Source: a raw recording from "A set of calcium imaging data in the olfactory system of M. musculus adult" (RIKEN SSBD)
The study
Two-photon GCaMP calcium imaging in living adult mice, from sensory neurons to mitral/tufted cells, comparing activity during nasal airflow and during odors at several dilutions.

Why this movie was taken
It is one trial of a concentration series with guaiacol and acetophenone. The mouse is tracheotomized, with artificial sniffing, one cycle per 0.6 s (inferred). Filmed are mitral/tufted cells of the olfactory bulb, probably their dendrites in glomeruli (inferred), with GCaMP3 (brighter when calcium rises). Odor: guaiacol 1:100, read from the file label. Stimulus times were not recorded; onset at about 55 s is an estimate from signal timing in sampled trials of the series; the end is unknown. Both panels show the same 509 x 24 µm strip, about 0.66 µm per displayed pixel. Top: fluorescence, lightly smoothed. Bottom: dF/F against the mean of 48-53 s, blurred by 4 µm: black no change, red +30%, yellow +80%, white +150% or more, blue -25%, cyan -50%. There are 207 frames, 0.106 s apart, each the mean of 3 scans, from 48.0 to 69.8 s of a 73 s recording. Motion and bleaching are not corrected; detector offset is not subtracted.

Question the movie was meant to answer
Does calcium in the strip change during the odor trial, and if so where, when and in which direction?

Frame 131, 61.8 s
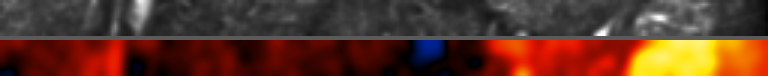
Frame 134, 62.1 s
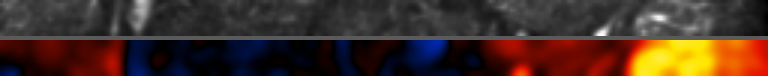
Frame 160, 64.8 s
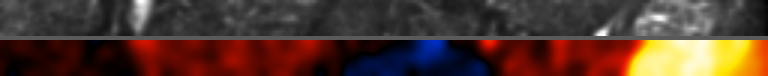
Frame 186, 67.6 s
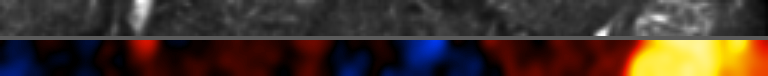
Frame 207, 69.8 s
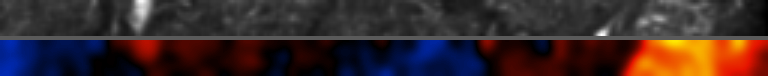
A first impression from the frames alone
Suppression does not return when the second glomerulus is strongly re-excited. Seen: the airflow rhythm between the sites is nearly absent while both strong territories, the thin process and the weak stretch are active. From 61.8 s it is back and larger than at rest (crests about 12-18%), although the second territory is again at about 120-135%, close to its odor-period level. Inference: the suppression does not simply follow that glomerulus's output. It follows the first territory, thin process, weak stretch or odor concentration instead. This argues against broad lateral inhibition driven by total excitation and leaves specific interglomerular wiring, a threshold number of active glomeruli, or a direct blunting of sensory neurons by odor. The notes mention release from suppression but do not use this dissociation.

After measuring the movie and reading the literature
One reactivated glomerulus alone does not silence nearby tissue
In one trial of one mouse, a smell damped the airflow rhythm of a patch of olfactory bulb, and the rhythm returned after the smell even though one strongly driven glomerulus about 200 micrometres away lit up again, so that glomerulus alone is not enough to cause the damping.

The decisive experiment, driving T2 alone in clean air, cannot be done with these files, and the one matched comparison leaves room for a small T2 effect.

Mitral and tufted cell dendrites in this strip pulse with each artificial sniff without odor. The first reader saw that guaiacol 1:100 removes this pulse from a patch of neuropil (C), and that it returns after odor although the second strong territory (T2) is bright again. This is seen, in 1 of 5 trials of one mouse. C's beat is 0.062 at rest, 0.023 in odor and 0.079 afterwards, against a null near 0.004. T2 fades to +1.15 at the end of odor, then climbs to +1.9, two thirds of its early peak, which the colour map clips. T1, the thin process and the weak stretch are off.

C's suppression and over-recovery occur in 5 of 5 trials. In acetophenone 1:2700 T2 is less than half as bright as at 1:300, yet C is suppressed equally (odor/rest 0.55 and 0.54). In 3 of 3 acetophenone trials C's beat at least doubles during odor while T2 does not fall overall. So T2's activity is not sufficient for C's suppression.

It is not shown to be without effect. After guaiacol, C's recovery with T2 on is 0.92 [0.81-1.02] of that with T2 off, and the left neuropil's 0.74 [0.55-0.97]. Within odor, once the shared time course is removed, T2 and T1 correlate similarly with C's beat (-0.31, -0.43); the weak stretch correlates best (-0.74).

The reader's further step, that this argues against broad inhibition by total excitation, does not follow. Total excitation was not measured in a 24 um strip, and nearly every other visible responder switches off at odor offset. Global normalization, specific wiring and odor action on airflow-sensitive sensory neurons all remain; the mechanism is untested.

Could processing create it? Averaging three scans reduces a 0.6 s beat by only 5%, equally in all periods. The 4 um blur cannot carry signal 220 um. Motion is about 0.1 px. Unsubtracted offset scales each region's beat but cancels in ratios. Slow bleaching is removed by the local trend fit. The excerpt ends at 69.8 s and its baseline is 48-53 s, so later events are unknown.

The probable source, Iwata 2017, was not open to check. Optogenetic mapping already shows that few neighbouring glomeruli strongly inhibit a given cell (PMC6367436; also PMC4801895). What is left as new is one after-odor event of that known kind.

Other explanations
1. Broad inhibition following total bulb activity (about 0.35 as the source of suppression). For: at odor offset T1, thin process and weak stretch all switch off, and probably much of the unseen bulb, so total drive falls although T2 stays on. A smaller residual effect (left 0.74, C 0.92) is what this predicts. Against: C's odor suppression is alike in Acp2700 and Acp300 despite a weaker T2, though T1 is similar or higher. The strip is 24 um tall, so the movie does NOT argue against this rival, contrary to the first reader.
2. Odor blunting airflow-driven firing in sensory neurons (about 0.25). For: left neuropil beats again at 61.0 s in Gua100 and C at 61.65 s, while T1 calcium is still decaying. Against: GCaMP3 decay lags spiking; left and C differ in depth and recovery.
3. Specific wiring from the weak stretch, T1 or unseen glomeruli (about 0.3). For: the weak stretch is the best correlate of C's beat, also with time removed (-0.74). Against: the left beat correlates with none of them (0.14, 0.01, -0.08); recovery in guaiacol trials is small; correlation is not wiring.
4. T2 is too far (about 0.1 as full account). Its near edge is about 220 um from C, T1's about 120 um. Published reach is several glomerular diameters (PMC4801895) to 1 mm (PMC6367436), so distance alone is unlikely.
5. Motion, bleaching, display, averaging or excerpting (<0.05); see full report.
6. T2's after-odor signal is slow calcium rather than renewed output. Against: it rises from 1.15 to 1.9 with a sniff-locked beat of 0.144. Lingering guaiacol and circuit after-discharge are not separated.

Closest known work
Nearest: PMC6367436 (opened). Light-driven glomeruli and single M/T recordings; strong lateral inhibition comes from about 5% of surrounding glomeruli, spread randomly, with no distance dependence to 1 mm. Same: most strong neighbours do not strongly inhibit a given cell. Left as new: only that after an odor one glomerulus stays on while a patch's airflow beat is back, in one trial.
PMC4801895 (opened): lateral effects weak in spiking, seen in membrane potential, short-lived (<50 ms), spanning over five glomerular diameters. Differs: optogenetic, no odor or airflow beat.
PMC11908152 (opened in passages): M/T glomeruli in awake mice; more excitation goes with more suppression in subsets, modelled as population normalization. Supports rival 1. Differs: concentration steps.
PMC13116878 (opened in passages): cites Iwata 2017 for airflow responses in about 50% of glomeruli at OSN axons and 80% at mitral dendrites. Supports the beat being an airflow response.
PMC12506969 (opened in passages): airflow sensing and bulb inhibition. Differs in cells and question.

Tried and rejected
Measurements against the reading:
- Gua100 has the lowest post/rest ratio of the five trials in C (1.21 against 1.31-1.96) and left (0.84 against 0.97-1.28). Gua100/Gua8100 is 0.74 [0.55-0.97] for left, 0.92 [0.81-1.02] for C, 0.67 [0.42-1.02] for the weak stretch. A partial T2-linked suppression is open, though one trial pair cannot separate it from trial variation.
- My first, overlapping-window comparison (1.23 against 1.28) looked closer to equality than the non-overlapping test.
- With common time course removed, T2 (-0.31) is not clearly weaker than T1 (-0.43) as a correlate of C's beat.
Not used: correlation of C's beat with T2 within the after-odor period, -0.76 in Gua100 but also -0.65, -0.60, -0.68 where T2 is silent, so shared drift.
The weak and middle stretches keep a reduced beat after odor in 5 of 5 trials, so most of that is not due to T2.
Dip in C amplitude near 65-66 s: also in Gua8100 near 65-67 s.

